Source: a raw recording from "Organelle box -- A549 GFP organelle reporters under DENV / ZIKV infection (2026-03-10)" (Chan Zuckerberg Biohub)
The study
Live A549 human lung adenocarcinoma cells, each well carrying one GFP-tagged organelle marker (NPM1, H2BC21, ACTB, SLC3A2 or G3BP1), were imaged in 3D every 6 h on a spinning-disk confocal: two uninfected wells, one Dengue-infected and one Zika-infected.

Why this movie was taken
It is one of 32 uninfected control fields with the NPM1 marker (wells A1 and B1; this is A1), for comparison with 8 Dengue and 16 Zika fields. It was not chosen for what it shows and may be uneventful. Left panel: GFP-tagged NPM1, a nucleolus marker, as a maximum projection that may not span the whole cell depth; gamma 0.7, fixed contrast, brightest parts can saturate. Right panel: the same field in label-free phase, one plane, reconstructed from brightfield. 0.353 µm per pixel. Only 4 frames, at 0, 6, 12 and 18 h after the first, so cells can move, divide or detach unseen in between. No virus was added here. Bleaching, drift and focus are uncorrected. Fields of one well may overlap and are not independent replicates.

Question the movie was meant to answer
Without infection, what do the NPM1 signal, cell shape and cell number look like over 18 h, and what, if anything, changes?

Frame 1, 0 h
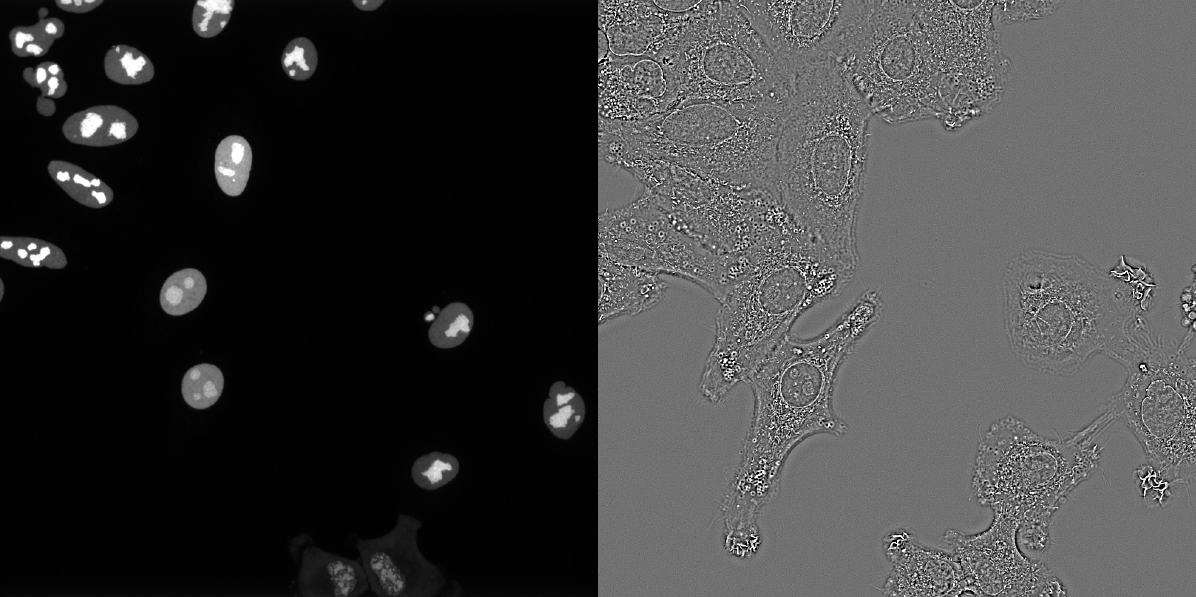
These are A549 lung carcinoma cells reporting NPM1, an abundant protein of the nucleolus's granular component. There NPM1 binds rRNA and ribosomal proteins in a liquid-like condensate where ribosomal subunits mature, while exchanging with a nucleoplasmic pool. Its distribution therefore reflects nucleolar organization, which depends on rRNA synthesis and is rebuilt after each mitosis. Flavivirus capsid proteins can enter nucleoli, so this uninfected field shows how much NPM1 and the cells vary without virus.

The population is already heterogeneous. Most nuclei concentrate NPM1 in one to several irregular nucleoli above a dim nucleoplasm, the form expected of active ribosome production, though saturation hides differences among the brightest. Two neighbouring nuclei instead have rounder, fainter nucleoli in a brighter nucleoplasm, so NPM1 is less strongly partitioned; reduced rRNA synthesis or stress could explain this, as could different reporter expression. At the lower edge, two adjacent cells carry NPM1 through the cytoplasm and in speckled nuclei, probably sisters rebuilding nucleoli after mitosis, although nucleolar disruption is possible. Lobed nuclei with buds or micronucleus-like bodies suggest the chromosomal instability common in carcinoma lines. The cells are adherent and spread, forming a patch bordering open substrate, with scattered cells beyond it, leaving room to migrate and divide.

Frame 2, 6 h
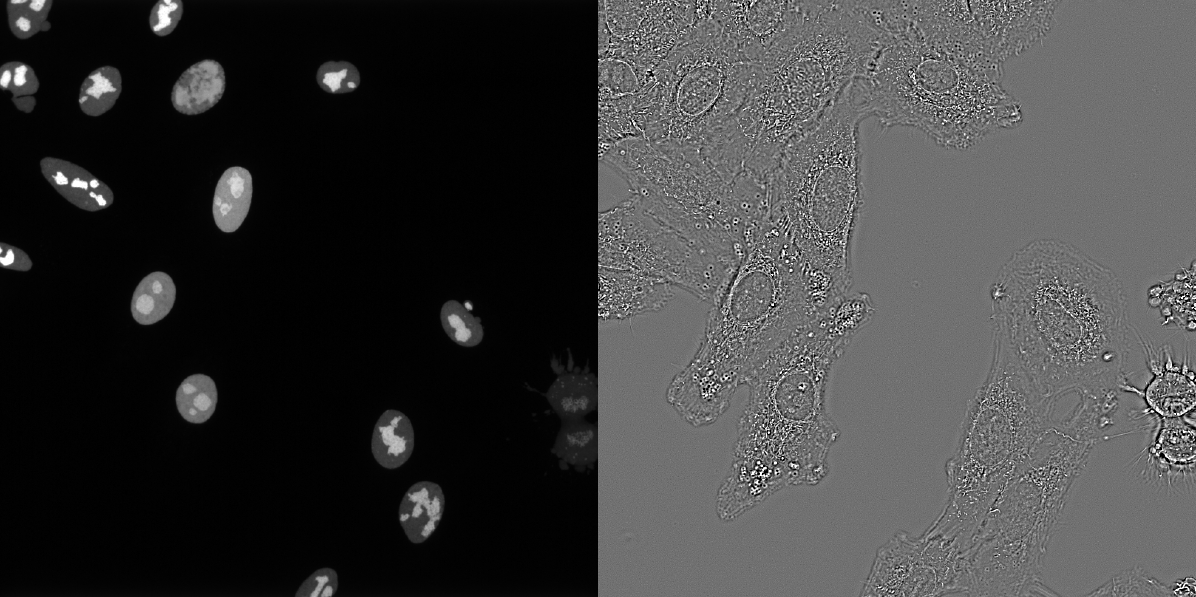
Cells are cycling, taking their nucleoli apart and rebuilding them. At the right margin, where a lobed interphase nucleus lay at 0 h, a cell is finishing division: two rounded, pressed-together daughters, still tethered by retraction fibres, carry dim NPM1 through the cytoplasm with two facing granular bands, probably NPM1 coating the separated chromosomes, where it is known to go in mitosis (PMC4032110). In the upper patch, a large oval nucleus has lost discrete nucleoli and carries NPM1 in a coarse mesh with dark gaps but a sharp border, which suggests prophase, when rRNA synthesis falls and chromosomes condense; nucleolar stress is an alternative. The lower-edge cells with cytoplasmic NPM1 are gone, and the nuclei nearby have irregular nucleoli, consistent with re-formation after mitosis, though migration makes their identities uncertain.

The oval nucleus at the patch margin now has fainter nucleoli, one ring-like, only about 1.6 times brighter than its nucleoplasm (at least 2.1 before), close to the two weakly partitioned nuclei below. Nucleoli elsewhere dimmed less and most kept strong contrast, so bleaching or focus explains only part of it. Its nucleoplasm did not brighten, as simple release from nucleoli would predict, so approaching mitosis, lower rRNA synthesis or loss of signal all remain possible.

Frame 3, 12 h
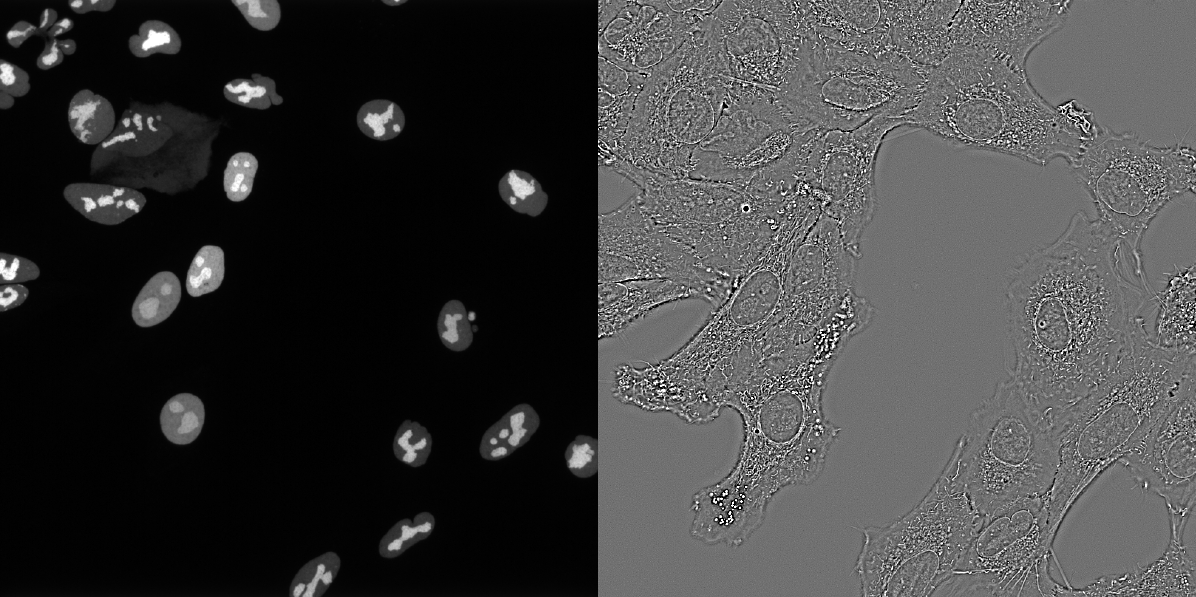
The cycling population has become denser: about two dozen nuclei are in view, up from 17, through division plus migration into the field. Cells now join the two groups along the upper side, while open substrate remains below and shrinks from roughly 43% to 32% of the field. The mesh-like nucleus is no longer seen, as expected if it went on to divide, though its daughters cannot be identified.

At the patch margin, two smaller nuclei share the unusually bright nucleoplasm of the single oval nucleus that was there, and both have compact, bright nucleoli. They are probably its daughters, which favours approaching mitosis over lasting stress as the reason its nucleoli had faded at 6 h. The two weakly partitioned nuclei below kept rounded, faint nucleoli without dividing, so theirs is a separate, stable state.

In the upper patch, a spread cell carries NPM1 through its cytoplasm yet keeps a large, dim nucleus with distinct nucleoli, its nucleoplasm less than twice as bright as its cytoplasm. That is not the mitotic pattern; the nucleoplasmic pool may have leaked through a ruptured envelope while nucleolar NPM1 stayed bound, although incomplete import after mitosis is possible. Nearby, a cluster of nuclear lobes or fragments, several with nucleolar NPM1, suggests faulty chromosome segregation.

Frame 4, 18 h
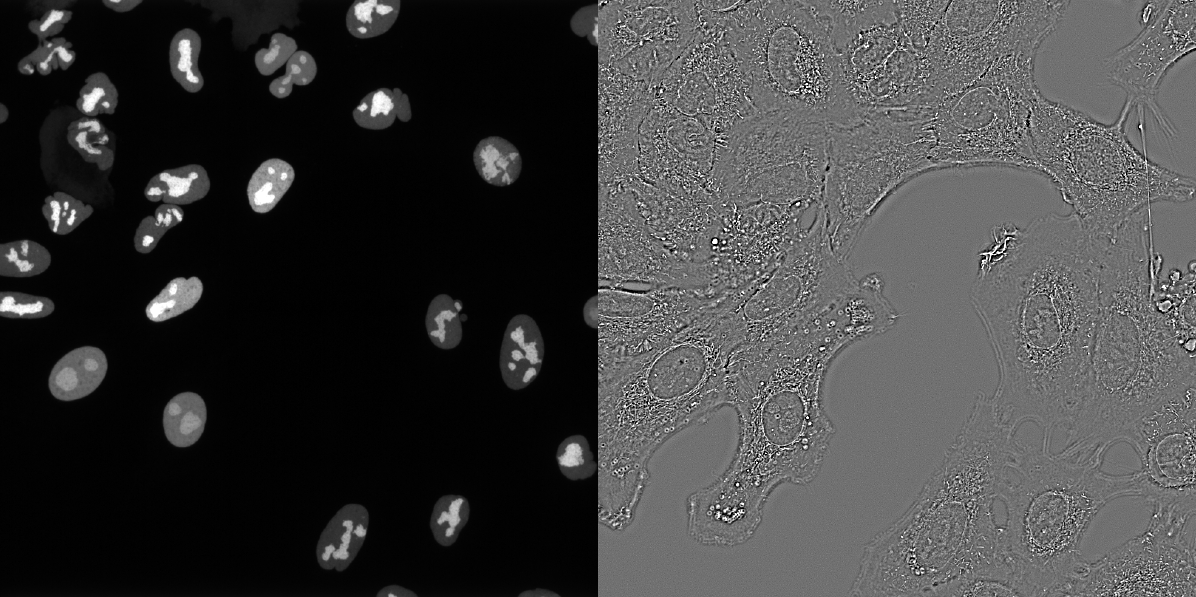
The probable sister cells are growing through interphase, unequally: one nucleus has enlarged by about a third (roughly 170 to 230 µm²) and its nucleolar area by about half, while the other has grown only slightly. In both, nucleolar NPM1 has brightened to near saturation, consistent with nucleoli maturing as ribosome production resumes. Both keep an unusually bright nucleoplasm, which supports common descent and suggests a shared reporter level, since bright nucleoli argue against NPM1 simply being displaced. The two weakly partitioned nuclei remain undivided, with rounded, faint nucleoli, so their state has lasted all 18 h; their nuclei are larger than at 0 h, so they are not shrinking or dying.

Cytoplasmic NPM1 appears in a cell at the left of the upper patch, in another at the upper edge and faintly at the upper-left corner. If the first is the 12 h cell, its cytoplasm has dimmed by about half or more and its nucleus has become folded, consistent with re-import after envelope repair, but migration leaves identity uncertain. Lobed and micronucleated nuclei persist, including a three-lobed one with weak nucleoli in a bright nucleoplasm; a similarly bright nucleus was cut off at the upper edge at 12 h, so it may have moved in and changed shape. On the bridge between the groups, one nucleus now has a frayed, spread nucleolus with lower contrast, possibly early disassembly before mitosis.

Nuclei now number just under thirty, through division and migration, and open substrate has shrunk to roughly a fifth of the field. Uninfected cells thus already show rounded nucleoli, cytoplasmic NPM1 and misshapen nuclei; none alone marks infection.

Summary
A549 cells concentrate NPM1 in nucleoli, where it is known to bind rRNA and ribosomal proteins while exchanging with a nucleoplasmic pool. Its layout therefore follows ribosome production and the cell cycle. At 0 h most nuclei had bright, irregular nucleoli, while two adjacent lower-edge cells carried cytoplasmic NPM1, probably after mitosis. At 6 h one pair of daughters was separating with NPM1 dispersed through the cytoplasm, and a large nucleus had a mesh-like pattern suggesting prophase. The oval nucleus at the patch margin had fading nucleoli. By 12 h two smaller, similarly bright nuclei lay there, probably its daughters; by 18 h their nucleoli had brightened and one nucleus had clearly enlarged. Two other nuclei kept rounded, weakly enriched nucleoli throughout. At 12 h a spread cell had cytoplasmic NPM1 alongside distinct nucleoli; envelope leakage is only one explanation. Cells stayed adherent and by 12 h bridged the two groups along the upper side, through division and migration, but an open area remained between them at 18 h.

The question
Partly answered. In all four frames most nuclei hold NPM1 in irregular nucleoli, typically four to five times brighter than a dim nucleoplasm (saturation makes this a lower bound), with no lasting field-wide shift; nucleoplasmic signal varies by about 10–15%, within what bleaching or focus could cause. Individual cells do change: dispersal at division (6 h), probable daughters with rebuilt nucleoli (12–18 h), and cytoplasmic NPM1 in a few cells (0, 12, 18 h). Most cells remain spread, with clear mitotic rounding in the 6 h pair. Visible nuclei number about 19, 17, 24 and 28, counting edge nuclei and lobed clusters approximately, and cell-free substrate falls from about half of the field to roughly a fifth. Nuclei rise by about half, but the field is open, so this is not a division rate. A blebbed body cut off by the right margin may be a dying cell, but death cannot be judged from it. Six-hour gaps, saturation and a single field prevent firm lineages, intensity trends or any comparison with infection.

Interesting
1. Two neighbouring nuclei kept rounded, weakly enriched nucleoli (about 1.6–1.8 times the nucleoplasm) for 18 h without visible division, while the nuclei enlarged by about a quarter to a third. They could have low rRNA synthesis, be in a long interphase or arrest, or handle the reporter differently; their total projected signal is not clearly higher than that of other nuclei. Nuclei with weak contrast also occur in other uninfected fields. The persistence is fairly certain, the cause is not. Test with 5-ethynyluridine labelling, fibrillarin and p21 staining, and endogenous NPM1 staining.

2. A nucleus in the right-hand group appears to keep a small NPM1-bright body beside it in all four frames, with a second, dimmer body clear at 0, 12 and 18 h. The bright one may be a micronucleus carrying rDNA and forming its own nucleolus, and the dim one a micronucleus without it; either could be a bud still joined to the nucleus. Identity of the cell is likely, the content is a guess. Test with lamin staining, rDNA FISH and 3D stacks.

3. The marginal oval nucleus lost nucleolar contrast before its probable division, more than its neighbours did, and both presumed daughters kept its bright nucleoplasm. NPM1 may leave nucleoli before mitosis, with reporter level inherited, although the nucleoplasm did not brighten as the nucleoli faded. Confidence is moderate at best, since the division was unseen. Test with imaging every 5–10 min using a histone marker and a cell-cycle reporter.

